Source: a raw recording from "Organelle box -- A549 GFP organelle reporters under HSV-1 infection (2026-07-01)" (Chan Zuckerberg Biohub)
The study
Live A549 human lung adenocarcinoma cells, each well carrying one GFP-tagged organelle marker, are left uninfected or given mCherry-tagged herpes simplex virus 1 (HSV-1) at MOI 3 and filmed on a spinning-disk confocal.

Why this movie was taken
It is one of 16 infected fields (well B1) for the NPM1 marker; 9 uninfected fields come from well A1. The collection records organelle markers with and without infection; this field was not chosen for what it shows. Top left: GFP-NPM1, a nucleolus marker, as a maximum projection that may not span the cells' whole depth. Top right: label-free phase reconstructed from brightfield, one plane. Bottom left: viral mCherry, which fills infected cells, one plane. Bottom right: Hoechst (DNA), one plane. Seven frames, at 0, 3, 6, 9, 12, 15 and 18 h after virus was added; 0.351 µm per pixel. Contrast is fixed, fluorescence has gamma 0.7, and the brightest parts can saturate. Bleaching, drift and focus are uncorrected. Cells can move, divide or detach unseen between frames. Fields of one well may overlap and are not independent replicates.

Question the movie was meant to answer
Do the NPM1 signal, DNA stain, cell shape and viral mCherry change over 18 h after virus is added, and if so when and in which cells?

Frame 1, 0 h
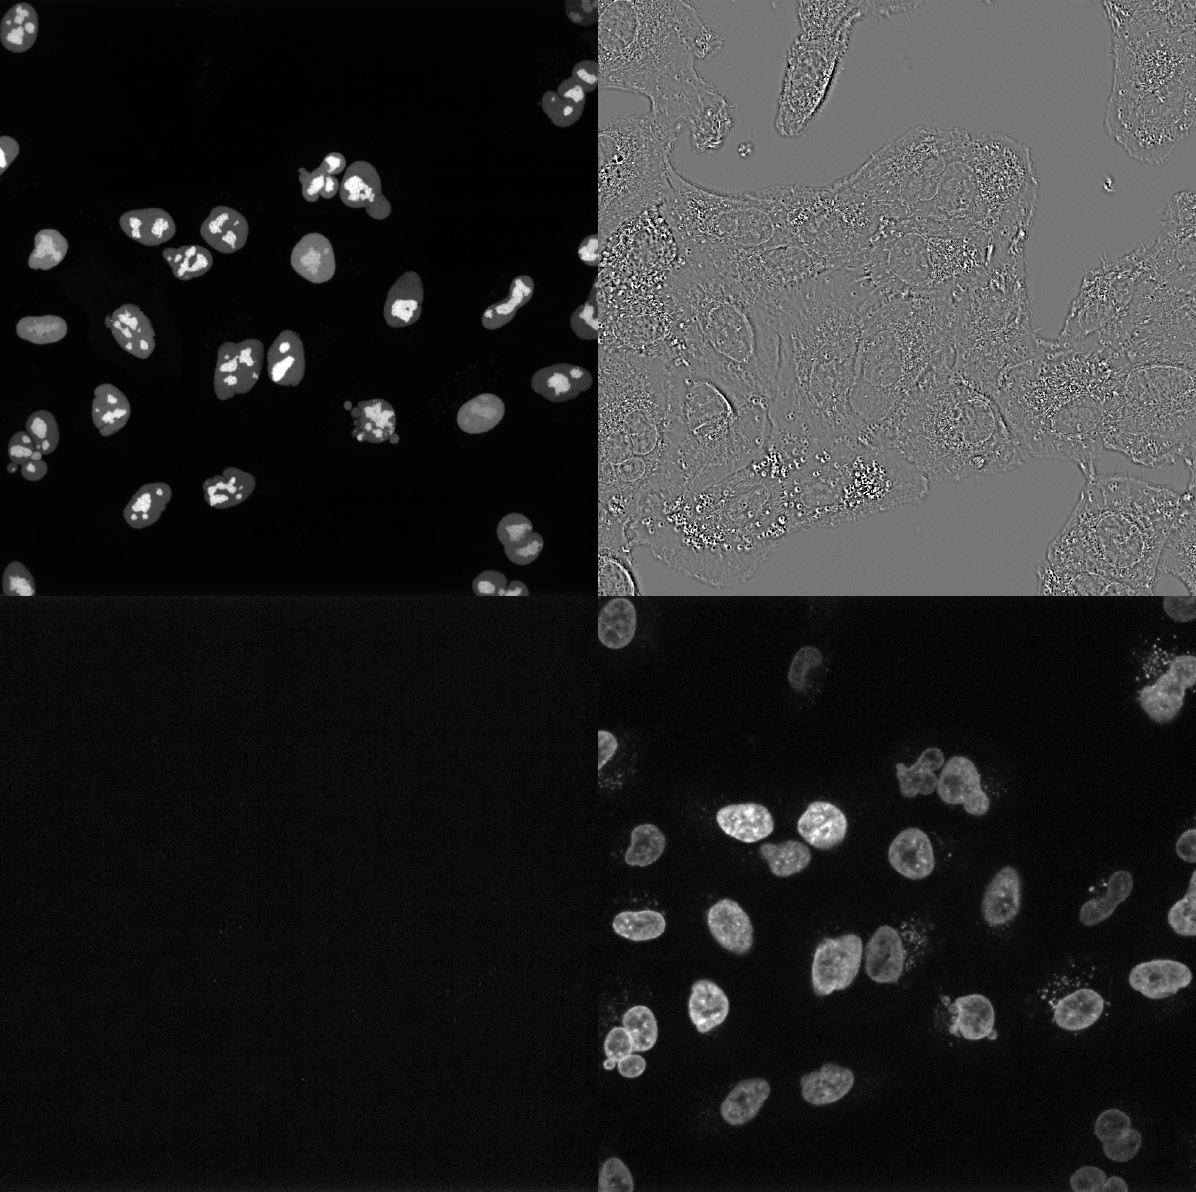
These A549 lung carcinoma cells assemble ribosomes in nucleoli, condensates that form around rDNA being transcribed by RNA polymerase I. NPM1 concentrates in the outer granular component, where pre-ribosomal particles mature, and exchanges with a nucleoplasmic pool. HSV-1 takes over the same nucleus: its genome enters through nuclear pores, is transcribed by host RNA polymerase II and is copied in replication compartments. In other work these compartments displace host chromatin and infection redistributes nucleolar proteins, so NPM1 can report nucleolar disruption, while mCherry reports viral gene expression.

At 0 h no cell shows mCherry filling it, as expected before viral genes are expressed; the few faint specks cannot be assigned to virions. Most nuclei hold one to several compact, irregular NPM1-rich nucleoli over a dimmer nucleoplasm, consistent with active ribosome production. A few have weaker nucleolar contrast, so cells already differ before infection could plausibly act. Hoechst shows interphase chromatin, but several nuclei are lobed or accompanied by micronucleus-like bodies, a starting abnormality that should not later be blamed on virus. Hoechst puncta beside some nuclei may be dye in lysosomes or cytoplasmic DNA. The cells are flat, spread and mostly in contact, some packed with granules or vesicles, with no widespread rounding.

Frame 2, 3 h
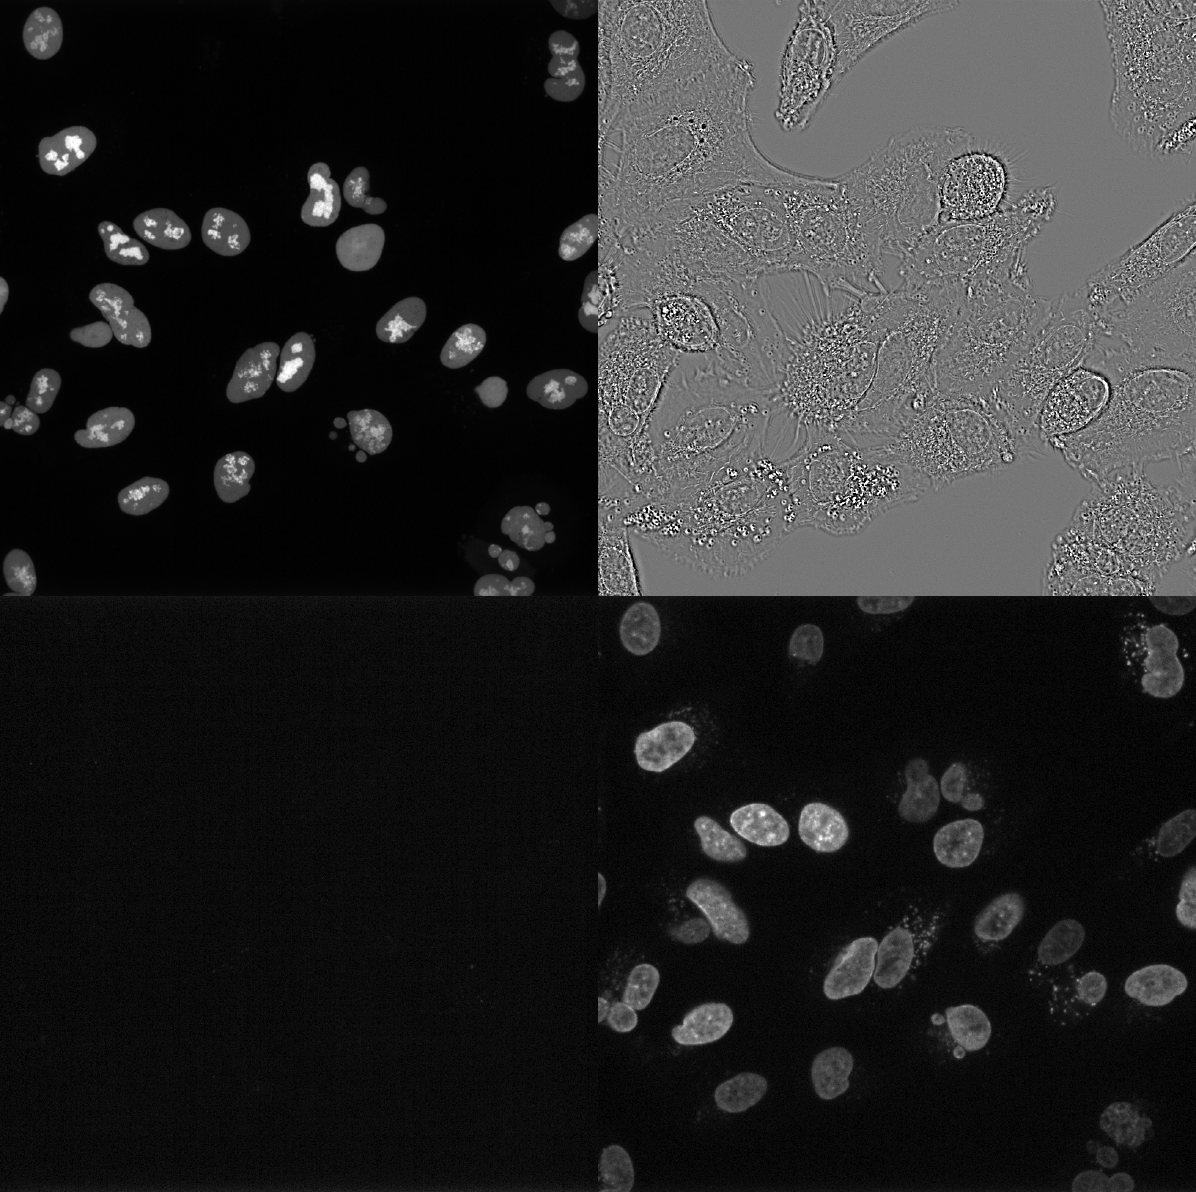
Nucleoli are coming apart in most nuclei before any viral mCherry is detectable. Their compact NPM1 bodies have become dimmer, ragged clusters of small granules, suggesting a loosening granular component; the typical nucleolus-to-nucleoplasm ratio falls from about 5.2 to 3.9. Of two adjoining central nuclei, one has fragmented nucleoli while the other keeps a dense pair, so the response is cell by cell. Other dense nucleoli persist nearby.

Uninfected fields given the same dye and light keep compact nucleoli at 3 h (ratio about 4.6 to 5.4), and another infected field shows the same granulation, so virus exposure is the likelier cause, although only one well of each kind is available. Incoming tegument proteins or immediate-early viral gene products could act before the reporter accumulates. In other cells, CDK9 inhibitors disperse the granular component, whereas blocking RNA polymerase II catalysis with alpha-amanitin has only a minor effect (PMC10723795); viral interference with transcriptional kinases is therefore one guess. The missing mCherry leaves infection of any single cell unproven here.

Two cells that probably match nuclei with weak nucleolar contrast at 0 h have rounded up; their nuclei are smaller with nearly uniform NPM1. Their earlier difference argues against attributing this entirely to virus. A third cell has also rounded. Elsewhere Hoechst shows no consistent chromatin displacement, so replication compartments are not yet evident.

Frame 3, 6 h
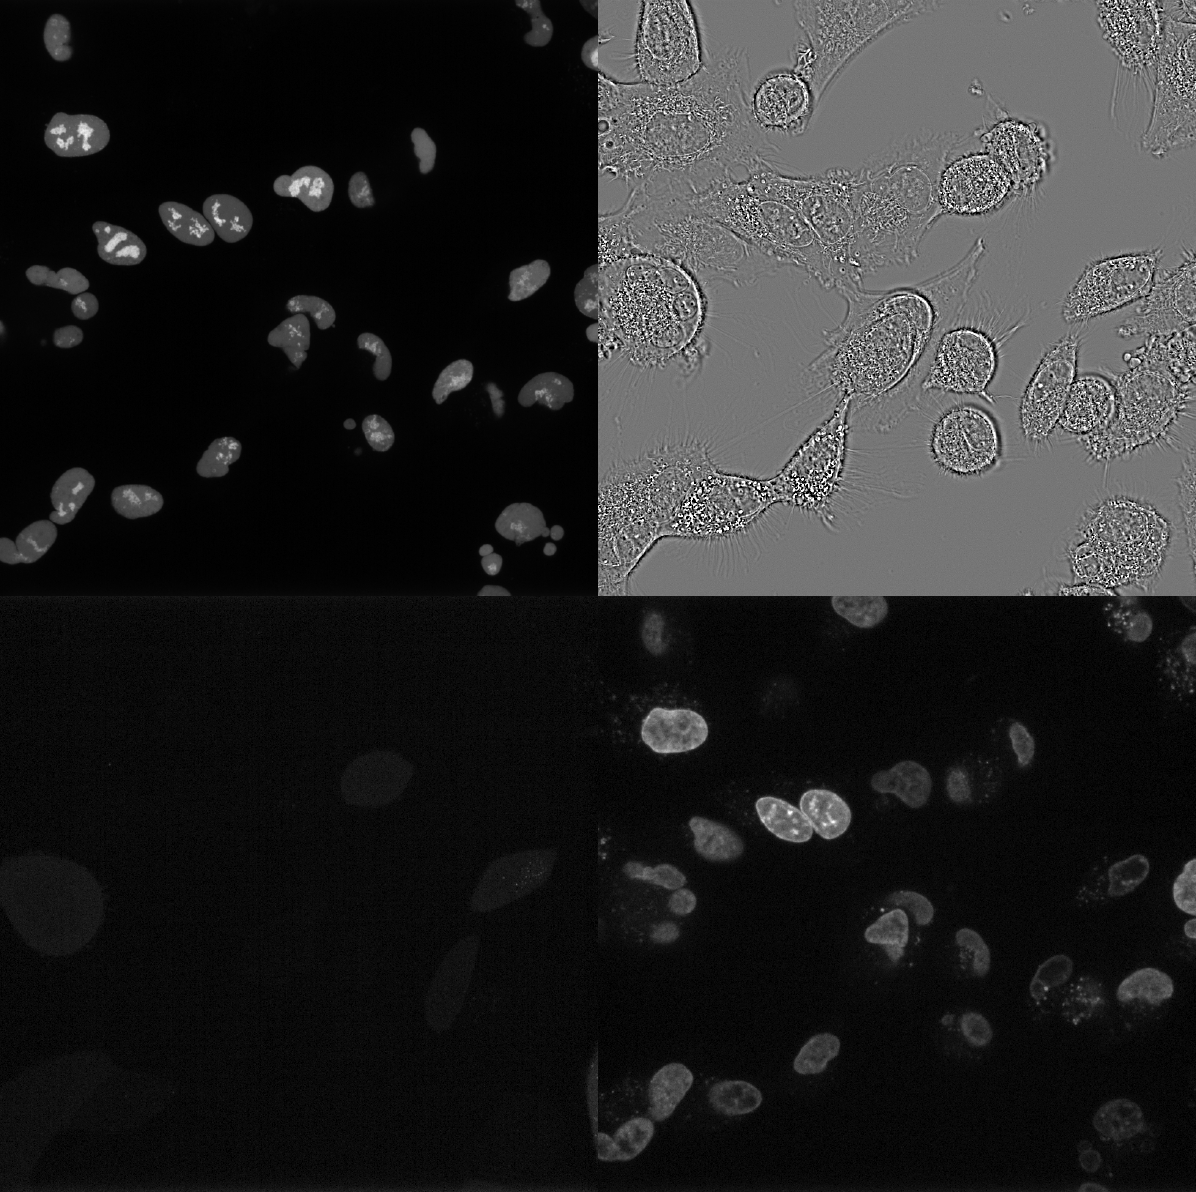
Viral gene expression is now detectable. Weak mCherry fills several cells, including two tapered cells whose Hoechst is confined to a nuclear rim around a darker interior. This probably reflects viral replication compartments pushing chromatin aside, although no viral DNA is labelled. Their NPM1 is mostly nucleoplasmic with faint granular remnants, as if the nucleolar scaffold no longer retains it. The granular-nucleolus cell that had already rounded by 3 h is also mCherry-positive, so here rounding preceded detectable reporter.

Many cells have contracted, leaving retraction fibres and opening gaps, probably through actin and adhesion loss. Some rounded cells still lack mCherry, but uninfected fields remain spread at 6 h, so the contraction goes with virus exposure even where no reporter is yet detectable. In the centre, what is probably the nucleus with dense nucleoli at 3 h now has only dim granules. By contrast, several flat, mCherry-negative cells retain bright nucleoli, some lobulated or granular. This strengthens a link between infection and NPM1 dispersal, but nucleolar raggedness alone does not identify infected cells.

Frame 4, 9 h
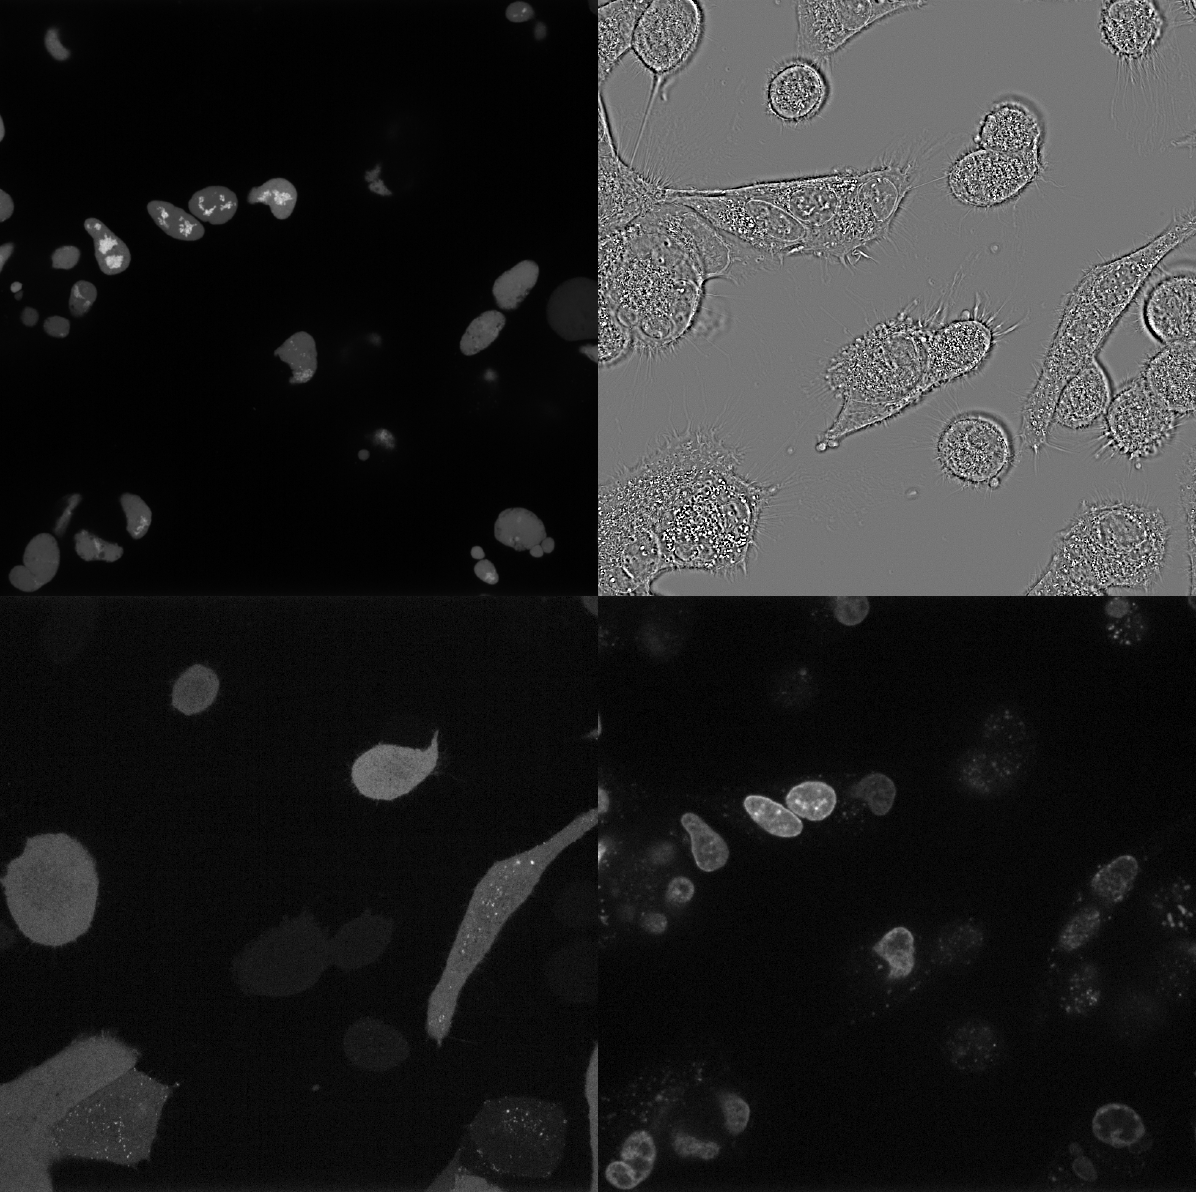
Viral gene expression is accelerating, and NPM1 retention collapses furthest in cells making the reporter. mCherry has risen strongly in cells faintly positive at 6 h and is now detectable in others, including an already rounded cell near the top. Such staggering probably reflects differing viral doses and entry times.

The two tapered cells now form one continuous mCherry-filled outline containing two nuclei. Viral glycoprotein-driven fusion could do this, but close apposition is not excluded. Their NPM1 is almost evenly nucleoplasmic, with small dark holes; their Hoechst is now mottled rather than a simple rim. A lower-right mCherry-positive cell has a Hoechst rim, nearly uniform NPM1 in its main nucleus and fine mCherry puncta inside that rim; only a satellite nucleus keeps a bright NPM1 speck. This is consistent with replication compartments.

At the right edge a rounded, barely mCherry-positive cell has NPM1 spread evenly through a disc as wide as the cell, with short Hoechst rods. Mitotic cells in uninfected fields spread NPM1 the same way, so this is probably a mitotic cell, although its rods are far dimmer than mitotic chromosomes there and an early envelope failure is possible.

Four nuclei in the flat mCherry-negative group keep bright, granular nucleoli, so raggedness can persist without complete dispersal. Rounding and gaps have increased; blurred NPM1 and missing Hoechst in other rounded cells probably mean nuclei lifted out of focus, not loss of protein or DNA.

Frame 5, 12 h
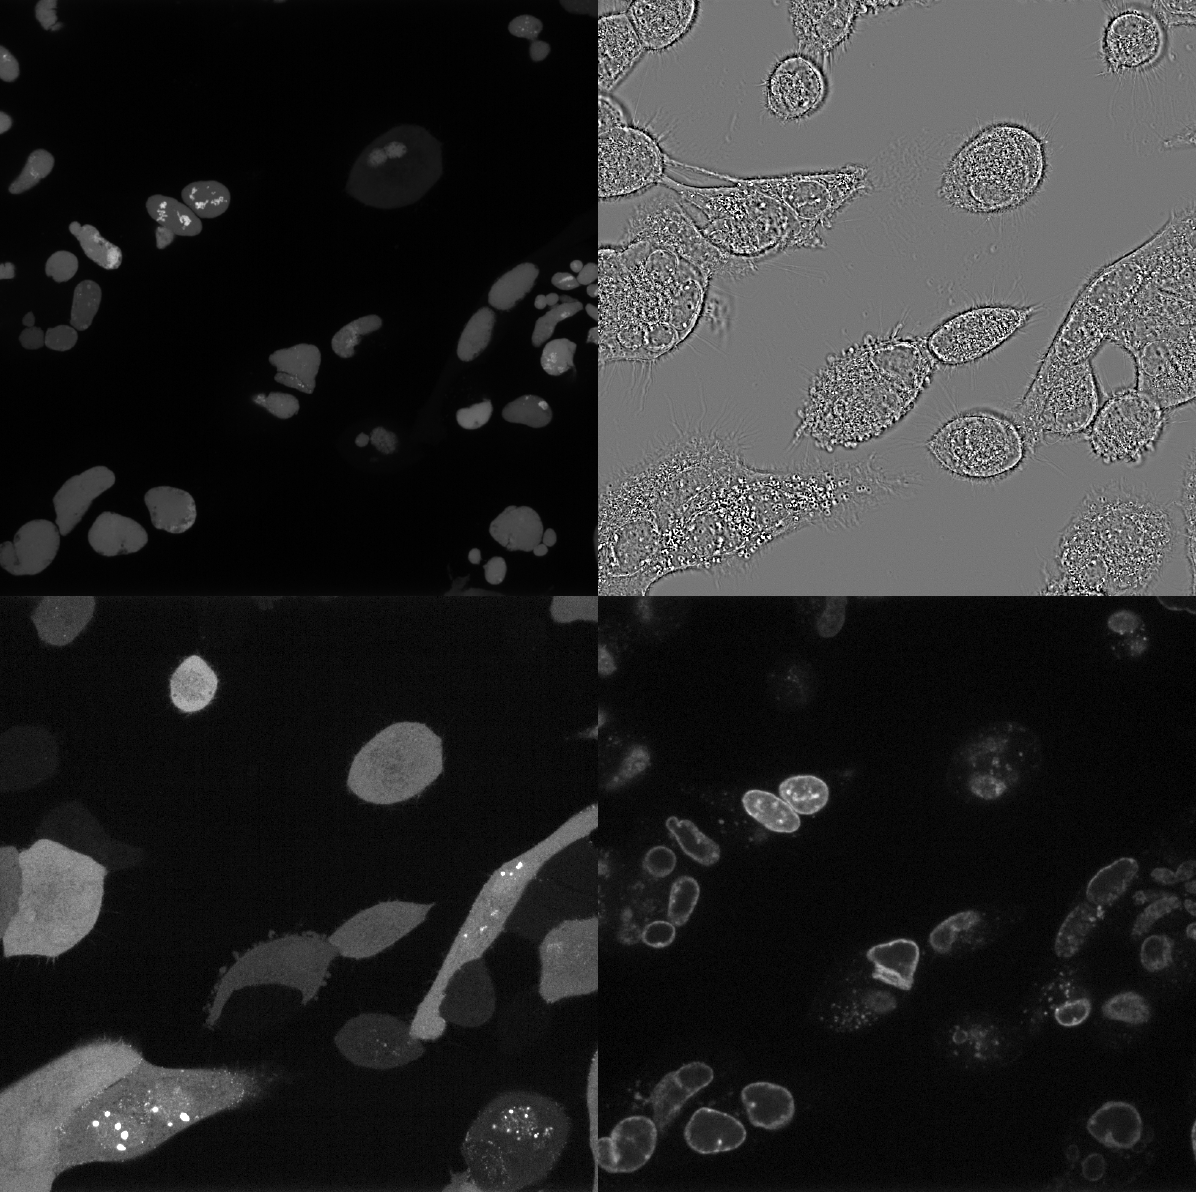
Infection now appears to be in a late nuclear phase in many cells: probable replication compartments fill the nuclei and press host chromatin against the envelope. mCherry has brightened and reached more cells. Hoechst forms thin rims in the lower-left group, left cluster and central cell, while NPM1 is nearly uniform. The lower-left nuclei have become rounder and look larger, consistent with swelling, although their cell re-spread at the same time.

The middle nuclear pair of the flat group keeps bright nucleoli and speckled chromatin without mCherry. A neighbour that has just become faintly mCherry-positive already has a Hoechst rim but still holds one bright NPM1 lump, so nucleolar loss is not complete when reporter first appears.

Bright mCherry puncta have grown, and in the lower-left and lower-right cells many of the largest sit inside the Hoechst rims. This favours intranuclear viral protein assemblies over lysosomes for those; tagged capsid protein VP26 forms nuclear aggregates in other HSV-1 strains (PMC3432071), but the tagged protein is not known here.

Rounding is partly reversible: right-edge cells have re-spread and a lower-left cell has extended a process. Where the NPM1-filled rounded cell lay at 9 h, a spread cell now holds a cluster of small, unequal nuclei with NPM1 back inside them, which fits mitotic exit without normal division. The two rounded upper cells, one bright and one nearly dark at 9 h, now share one evenly mCherry-filled outline, strongly suggesting fusion. GFP faintly fills this outline around bright bodies, possibly NPM1 leaking from the nucleus.

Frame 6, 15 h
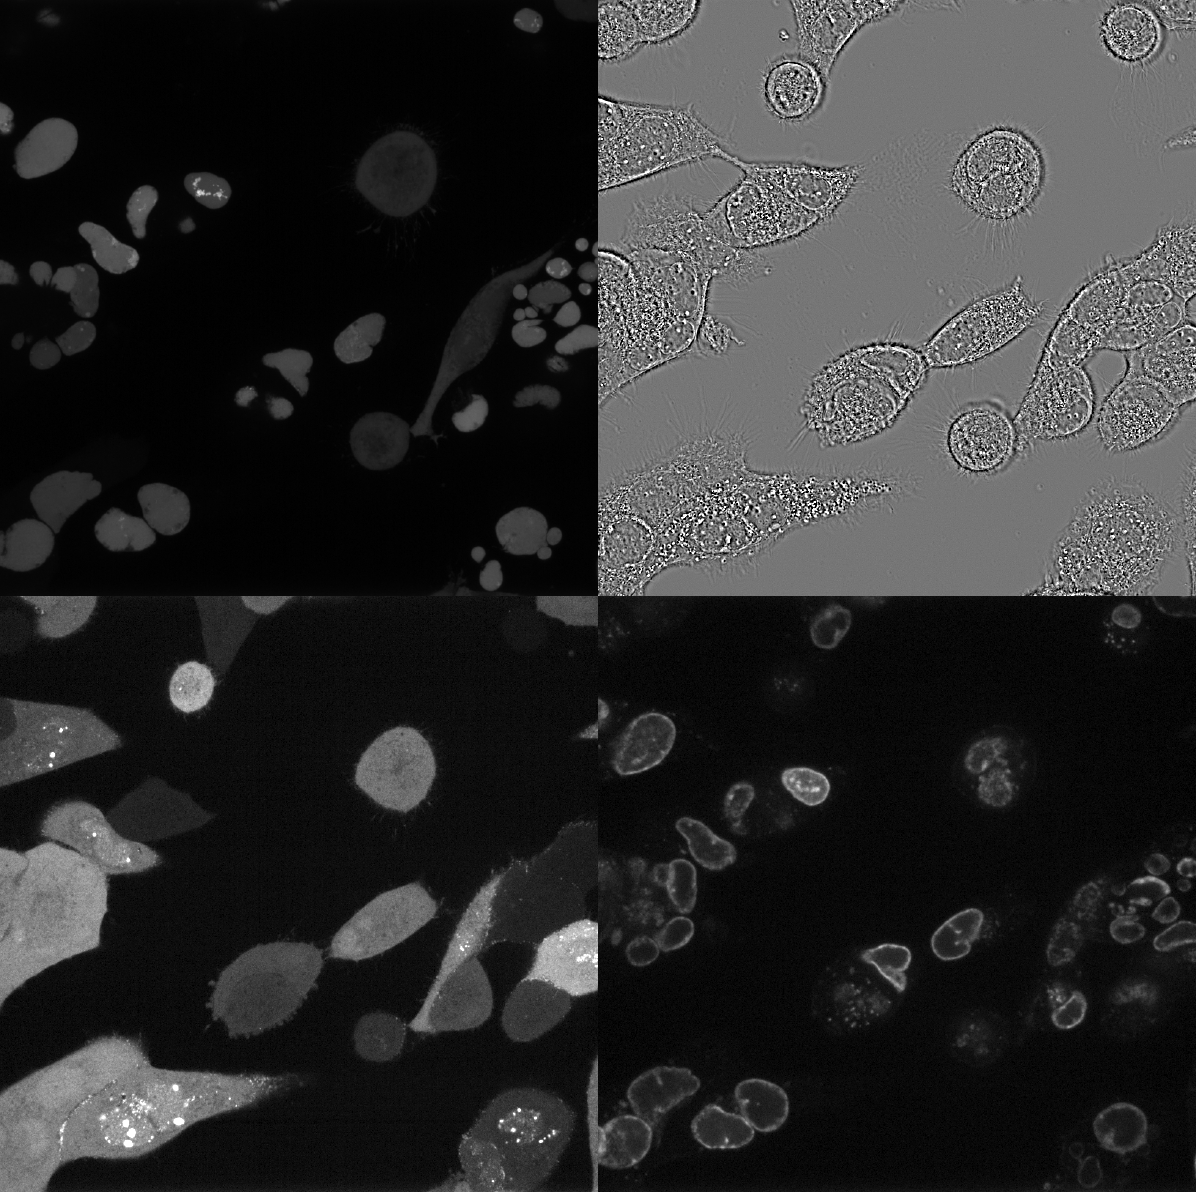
Several late infections are now losing the barrier between nucleus and cytoplasm. GFP-NPM1 spreads through the tapered cell on the right and two rounded cells, including the upper one whose bright bodies have gone, while Hoechst there is patchy; a faint GFP haze also begins around the upper lower-left nucleus. Virus-driven lamina and envelope breakdown is likely, perhaps with cell death; the DNA does not look like mitotic chromosomes. Retained mCherry suggests their plasma membranes still hold.

The flat group is entering infection in turn. Of its middle nuclear pair, one keeps bright nucleoli and speckled chromatin outside detectable mCherry, and the other can no longer be placed. A faintly mCherry-positive cell beside it holds a crescent nucleus with only granules and mottled Hoechst; its dim Hoechst and bright nucleoplasmic NPM1 fit the group's fourth nucleus better than the missing pair member. A neighbour, now strongly mCherry-positive, has nearly uniform NPM1 with a few remnants. The central nucleus has enlarged inside a Hoechst rim, from about 110 to 190 square micrometres in projection, as nucleolar traces faded.

In the adjoining central cell, mCherry has risen in the round body it skirted at 12 h, but that body stays dimmer behind a sharp border and has its own nucleus. This fits an overlapping or engulfed cell starting its own expression rather than fusion, which would have mixed the cytoplasm. An upper-left cell has re-spread, so rounding remains reversible even with mCherry present.

